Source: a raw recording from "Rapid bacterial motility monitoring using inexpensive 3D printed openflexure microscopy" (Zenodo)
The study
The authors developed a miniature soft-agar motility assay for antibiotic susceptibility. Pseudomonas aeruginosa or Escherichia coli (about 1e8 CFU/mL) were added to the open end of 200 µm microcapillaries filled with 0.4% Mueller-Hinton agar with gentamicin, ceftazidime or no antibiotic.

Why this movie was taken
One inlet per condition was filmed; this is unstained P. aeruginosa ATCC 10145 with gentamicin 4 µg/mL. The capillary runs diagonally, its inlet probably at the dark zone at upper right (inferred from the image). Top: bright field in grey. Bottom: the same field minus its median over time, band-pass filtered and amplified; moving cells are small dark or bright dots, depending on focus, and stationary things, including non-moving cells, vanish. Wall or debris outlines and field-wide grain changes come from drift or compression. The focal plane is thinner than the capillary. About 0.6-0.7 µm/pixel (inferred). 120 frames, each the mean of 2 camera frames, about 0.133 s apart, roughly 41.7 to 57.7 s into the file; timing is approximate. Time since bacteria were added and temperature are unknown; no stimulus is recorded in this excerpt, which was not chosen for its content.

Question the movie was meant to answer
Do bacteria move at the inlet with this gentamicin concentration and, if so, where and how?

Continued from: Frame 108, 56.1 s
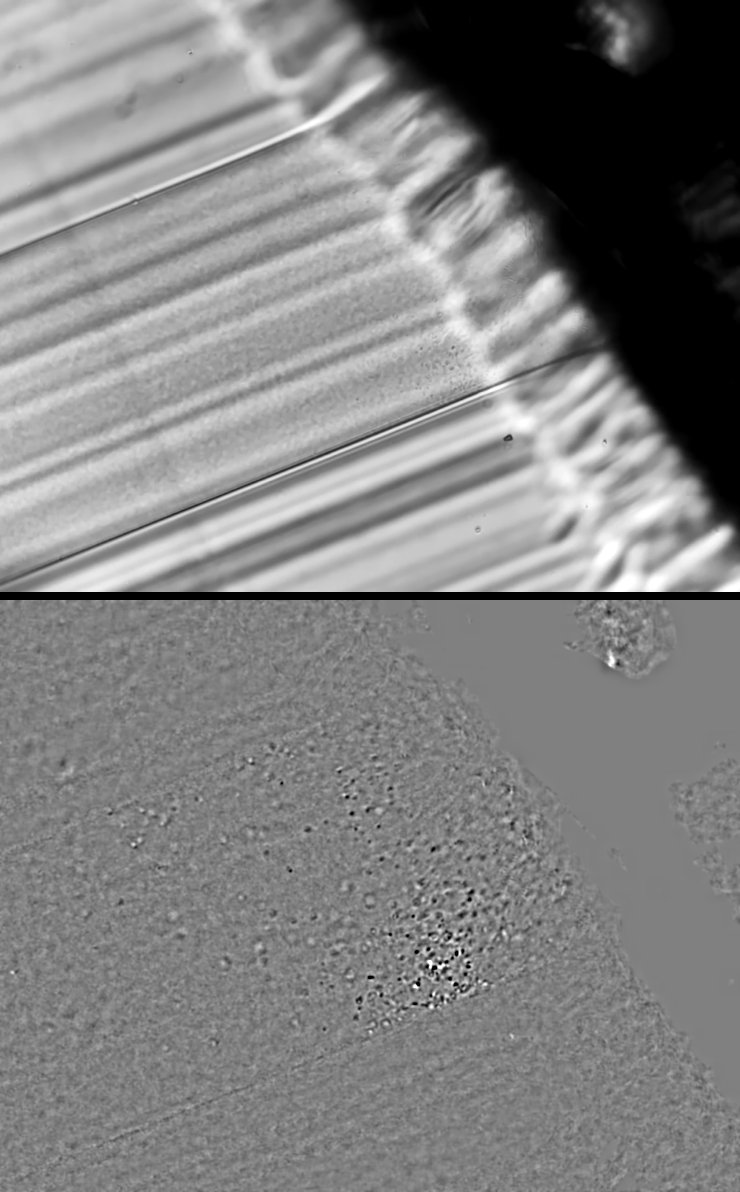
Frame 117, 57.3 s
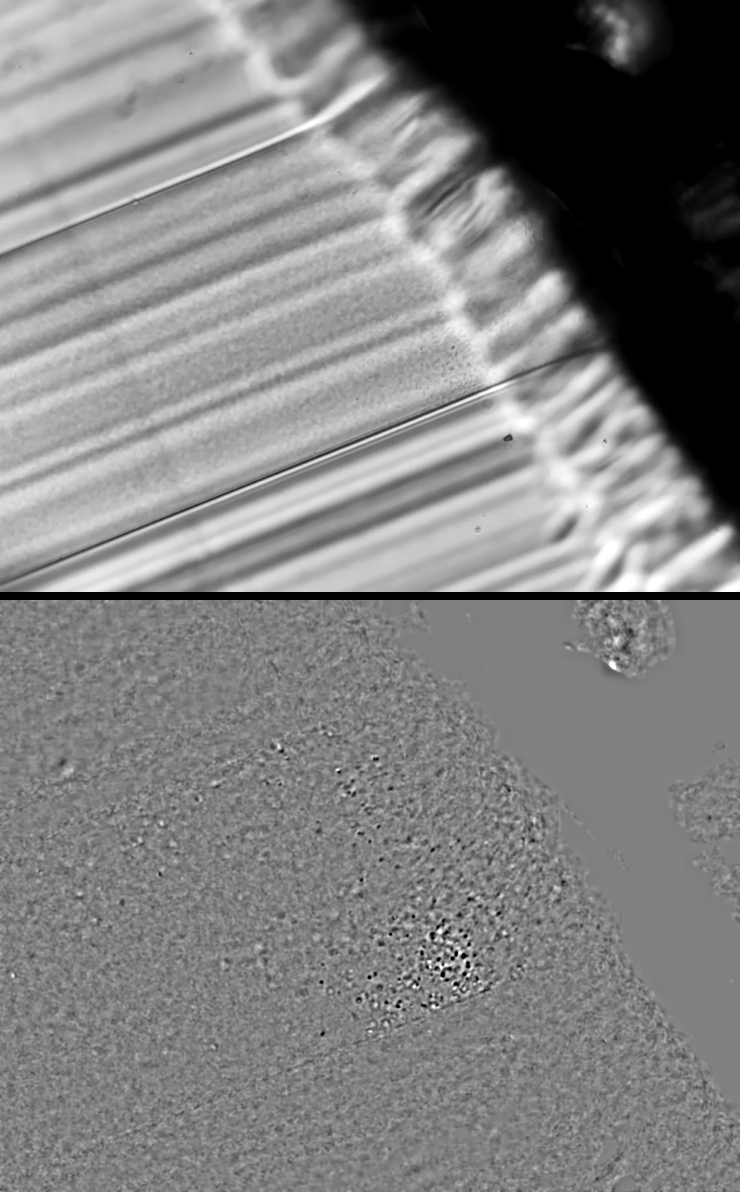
Two inlet cells swim inward during this 1.2 s. Along the side wall, a cell glides about 11 µm deeper through the crowd at roughly 10 µm/s from 56.2 s. Near the inlet, another becomes traceable at 56.8 s and covers about 11 µm in half a second, at 20 µm/s or more, heading into the crowd. Both exceed the 1-2 µm expected from diffusion, and cells close to them hold still.

Most others remain held or jostling. The clearest sparse-group cells stay within about 1-3 µm, while typical swimming would carry them roughly 25-60 µm. A dark cell just beyond the crowd's inner edge is distinct by 56.8 s and then barely moves. The two dark cells deeper than the sparse group fade between 56.1 and 56.5 s without a track, so the suggestion that they had lodged in gel pores is less secure. They may have changed depth, swum off too fast to resolve or been hidden as the compression grain roughened.

By 57.3 s many crowd cells look ring-like and its inlet-side margin fades. The wall outlines strengthen from 56.8 s, but the walls have shifted by less than 0.1 µm and keep their sharpness; cells changing depth or compression explain the fading better than departure. The crowd as a whole does not advance. Motility at 4 µg/mL gentamicin is uncommon and brief, but present.

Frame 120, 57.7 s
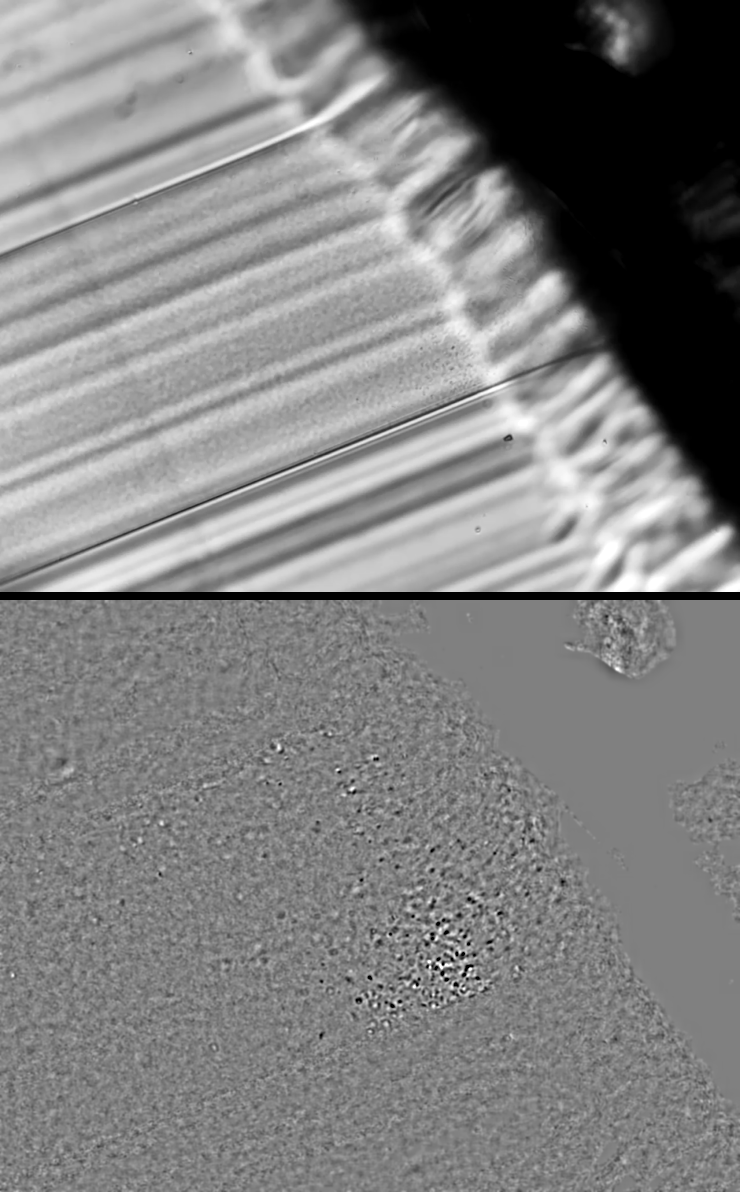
The excerpt ends with two cells still swimming. The one that entered from the inlet side covers a further 7-9 µm in 0.4 s, close to 20 µm/s, and the one gliding along the side wall adds about 4 µm. Both head deeper into the capillary. Diffusion would give about half a micrometre, so their flagella are still turning.

Most inlet cells stay put. The clearest sparse-group cells and one between that group and the crowd stay within about 1 µm, and a dark cell just beyond the crowd's inner edge shifts little more. Typical swimming would carry them roughly 8-20 µm, but diffusion alone predicts only about half a micrometre, so this does not show that the gel confines them.

Across these 16 s, about a dozen cells make runs of roughly 8-25 µm at 10-30 µm/s, and one can be followed through several. Gentamicin at 4 µg/mL has therefore not abolished swimming. In the untreated capillary of the same dataset, runs are about three times as common per detected cell and longer. Gel of the same stated composition does not by itself prevent longer runs, so the drug may be reducing motility; one capillary per condition, at an unknown time after loading, cannot prove it.

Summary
*P. aeruginosa* swims with a single polar flagellum powered by the proton-motive force. At a soft-agar inlet it must thread through water-filled pores, where in other work it runs, is trapped, reorients and escapes [PMC13188907]. Gentamicin acts on the ribosome, so it would weaken motility only indirectly. How is uncertain: in *E. coli*, lethal aminoglycosides raise the membrane voltage rather than simply collapsing it [PMC7406350].

From 41.7 to 57.7 s, a dense population sits just inside the inlet against one side wall, with a sparser group toward the opposite wall and a few cells deeper. Most trackable cells shift only about 1-4 µm within the intervals followed, or change contrast as they probably tilt or move in depth. Against this background about a dozen cells swim in traceable runs of roughly 8-25 µm at 10-30 µm/s, in differing directions, while neighbours hold still. The longest-followed cell moves for some 4 s (45.1-49.2 s) along about 60 µm of path with turns, on the crowd's inlet side. Sparse-group cells run at 45.6-46.4, 48.8-49.9, 50.0-51.1 and 53.3-54.1 s, and two cells are still swimming inward at the end. The crowd keeps roughly the same extent throughout. Abrupt changes of grain and contrast every 2 s come from video compression; the walls stay sharp and move less than about 0.1 µm.

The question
Yes: some cells swim at the inlet with 4 µg/mL gentamicin, on the inlet side of the crowd, along its side wall, at its inward edge and in the sparse group. They do so in short runs separated by stops and turns, and there is no collective advance into the lumen. Most cells do not visibly swim. Runs are about a third as frequent per detected cell as in the untreated capillary of the same dataset, where they are also longer; ceftazidime capillaries show similar or lower frequencies than this one. This suggests reduced rather than abolished motility. It is not proof, since there is one capillary per condition, filmed at an unknown time after loading and at one focal depth. Fast cells, out-of-focus cells and immobile cells could be missed, and the movie does not show whether still cells are trapped, weakened or dead.

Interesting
1. The crowd stays against one side wall. The cells may occupy a fluid gap or looser gel there, or may have been deposited during loading. The location is clear in this focal plane, the cause a guess. Focal stacks with fluorescent tracer beads, across several capillaries, would test it.

2. A sparse-group cell stays within a few µm for 8 s, then swims off in two runs with a sharp turn between them (50.0-51.1 s). Stillness here can mean a trapped or pausing swimmer rather than a dead motor. Confidence is high in the movement, low on why it waited. Longer, faster, uncompressed imaging with a membrane-potential dye, plus untreated and non-flagellated controls, would show how many still cells are energised.

3. A few cells appear well ahead of the crowd, with spots recurring in one deep area at 46.0, 50.0, 54.2 and 57.7 s. They could be early swimmers that later stopped, and two sparse-group cells do run deeper here (50.6-51.1 and 53.3-54.1 s), or cells carried in by filling. Confidence is moderate that some are cells, low on their origin. Filming from loading onward, alongside killed cells, would show how they arrived.

